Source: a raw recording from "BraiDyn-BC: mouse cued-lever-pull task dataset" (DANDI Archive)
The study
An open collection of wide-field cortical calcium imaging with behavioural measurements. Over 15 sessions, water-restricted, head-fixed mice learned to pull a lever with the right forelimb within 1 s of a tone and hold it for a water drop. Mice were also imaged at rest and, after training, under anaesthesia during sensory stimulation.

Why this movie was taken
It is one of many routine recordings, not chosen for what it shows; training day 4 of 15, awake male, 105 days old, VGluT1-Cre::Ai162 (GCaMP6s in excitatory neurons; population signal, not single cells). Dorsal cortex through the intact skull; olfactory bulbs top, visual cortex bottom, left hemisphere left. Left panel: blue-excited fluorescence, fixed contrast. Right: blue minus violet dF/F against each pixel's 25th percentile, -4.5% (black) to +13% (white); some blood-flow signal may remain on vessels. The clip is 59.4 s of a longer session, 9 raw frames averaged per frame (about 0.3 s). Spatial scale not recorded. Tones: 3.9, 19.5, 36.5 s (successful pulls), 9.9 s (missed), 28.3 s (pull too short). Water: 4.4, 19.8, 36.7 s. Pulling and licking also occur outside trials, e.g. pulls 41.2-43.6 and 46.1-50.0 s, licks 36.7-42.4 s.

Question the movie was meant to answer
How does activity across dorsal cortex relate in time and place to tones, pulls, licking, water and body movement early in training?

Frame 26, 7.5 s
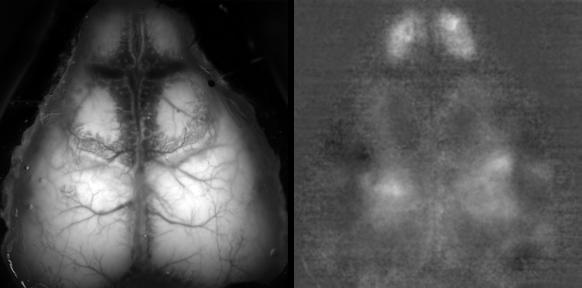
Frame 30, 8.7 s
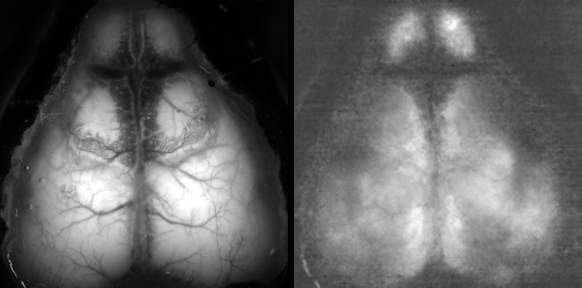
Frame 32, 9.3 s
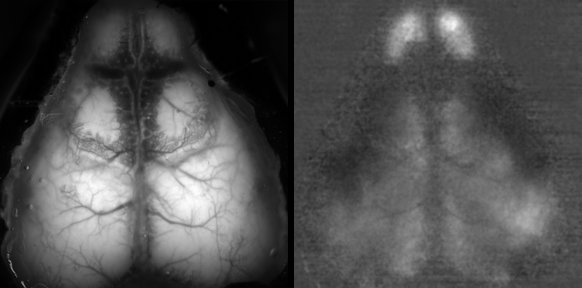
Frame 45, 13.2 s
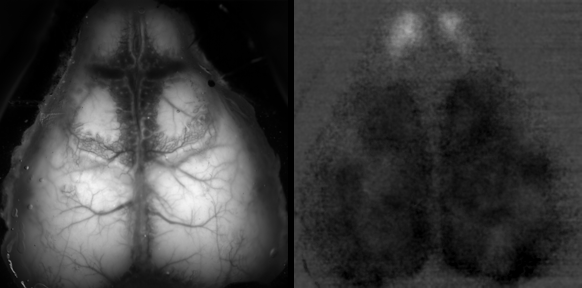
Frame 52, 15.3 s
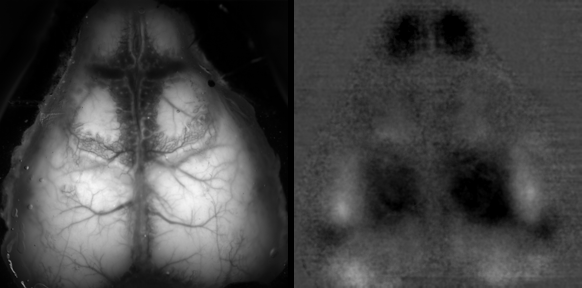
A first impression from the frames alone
A rapid venous brightening marks every new lick bout, with or without tone, water or pull. Seen: the sinus and the same branches brighten at all ten lick onsets after the clip begins (for example 4.8, 15.6, 20.1, 27.6, 32.1, 36.9, 44.1, 52.5 and 57.6 s), usually within one or two frames. At the end of the last bout the signal clears within 0.3 s. Established: veins hold no excitatory neurons, and neurovascular dilation takes about a second and would darken vessels. Inference: less light-absorbing blood in the veins, squeezed out as the body braces (a Valsalva-like pressure rise). This would act as a whole-brain mechanical signal locked to voluntary action. It also contaminates the first half second of any movement-aligned average from such data.

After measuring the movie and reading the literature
Brain veins brighten as lick bouts begin
When a head-fixed mouse starts a bout of licking, the large midline vein on top of its brain and some veins joining it brighten for about a second, probably because they briefly hold less light-absorbing blood, and this leaks into the supposedly blood-corrected map of brain activity.

When this mouse begins a bout of licking, the superior sagittal sinus and a few veins joining it turn bright. Vein diameter, pressure and focus were not measured, so the cause is untested. The observation holds: the sinus rises relative to neighbouring cortex at 10 of 10 lick onsets, and no shifted set of onsets in 2,000 matched the mean. It happens with and without tone or water. It starts within a frame of the first lick and usually fades within a second, however long licking lasts. Counting five awake movies from four mice, 40 of 44 onsets show it, only 5 of 8 in the later session of the same mouse. It is not seen under anaesthesia.

Some of the effect is a matter of scale. In absolute light the sinus gains about as much as its brighter flanks, and more than both at 4 of 10 onsets. It still has a life of its own. At 8.7 s the cortex beside it brightens strongly and the sinus gains little, so cortical light scattered over the vein is not enough. Dark bone and suture hardly change, which excludes a lamp or stray-light artefact.

It is also selective among vessels. The right bridging branch responds strongly and a posterior vessel of similar darkness hardly does. That argues against a simple loss of focus, as does negligible sideways shift. Yet contrast falls slightly at onsets, and dark pixels elsewhere brighten a little in the task movies, so some axial motion may contribute.

Brightening in blue and in the reconstructed violet fits less absorbing blood. Eyre and colleagues found such an early haemoglobin fall in draining veins at locomotion onset, and cite earlier evidence of a pressure rise just before walking. What is left as new is modest: lick bouts in a lever task show a similar event, and it survives a simple violet subtraction near the midline.

The proposed bracing squeeze remains open. Pulls without licks give the rise in only 2 of 16 cases, though most were small. The resting mouse's strongest movement shows no corrected sinus rise, and load-sensor values track the signal in two of four task movies. These facts fit a lick-linked event at least as well as whole-body effort.

The source paper does not discuss it in the passages searched. Nine-frame averaging blurs latency but cannot produce the alignment. The authors' regression correction was not tested, so the caution applies to simple subtraction near the midline; the first reader's warning about any movement-aligned average is wider than the evidence.

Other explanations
Axial motion or defocus (15%): contrast gain falls at onsets, and in the task movies lateral dark pixels brighten more than paler ones (main 1.27%, GC#124 day 11 1.85% in the darkest class), as blur would give. Against: similarly dark vessels differ (0.14% vs 2.48%), and in the resting mouse lateral darkness does not predict the response. Movement of the brain confined near the midline is not excluded. 
Dark baseline plus scattered cortical fluorescence: contributes to the size of dF/F (absolute gains similar), but the 8.7 s cortical event and the anaesthetised waves leave the sinus excess negative. 
Global stray light or lamp change: rejected; dark frontal suture and skull rim gain only 0.9 to 1.1 units vs 33.5. 
Neurovascular dilation: wrong sign and too fast as main cause (established knowledge). 
Oxygenation change, or active venous constriction: not excluded. 
Excerpting and averaging: nine-frame averaging limits latency to 0.3 s but cannot create the alignment; baseline choice (25th percentile) scales amplitudes but not times; simple blue-minus-violet subtraction leaves the residue and is not the authors' regression.

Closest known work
PMC11931294 (opened; Eyre 2025): early fall in total haemoglobin in draining veins of the sagittal sinus and in meningeal veins at locomotion onset, awake head-fixed mice, 2,343 events in 40 mice, size unrelated to locomotion size. Same: vessel class, sign, speed, onset character. Differs: walking on a ball, spectroscopy in a thinned window; no lick bouts in the passages read and no GCaMP map. It cites Gao and Drew for dural constriction and a pressure rise just before locomotion (full paper not found). Left as new: the same kind of event with lick bouts in a lever task, and a residue after violet subtraction. 
PMC4181491 (opened): most dural vessels constrict and pial vessels dilate in locomotion; single vessels, no sinus. 
PMC12119086 (opened in part): GFP brightens at locomotion onset through haemodynamic occlusion; authors suspect the sagittal sinus in ACC. Two-photon; sinus not measured in the passages read.

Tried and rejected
Not supported: amplitude depends on the pause before the bout (rho -0.22, 0.14, -0.05, -0.05); duration follows bout length; lateral motion; global stray light. Dropped from my earlier draft: an 'all-or-none' event (never tested), and the statement that it is plainly not specific to licking (only 2 of 16 lick-free pulls show it). The local absolute excess over surrounding pixels averages near zero (sinus -3.2, branch +0.7), which does not favour my reading by itself. Sinus width could not be fitted. Searches for the abdominal-pressure work and the full Gao and Drew paper found neither.

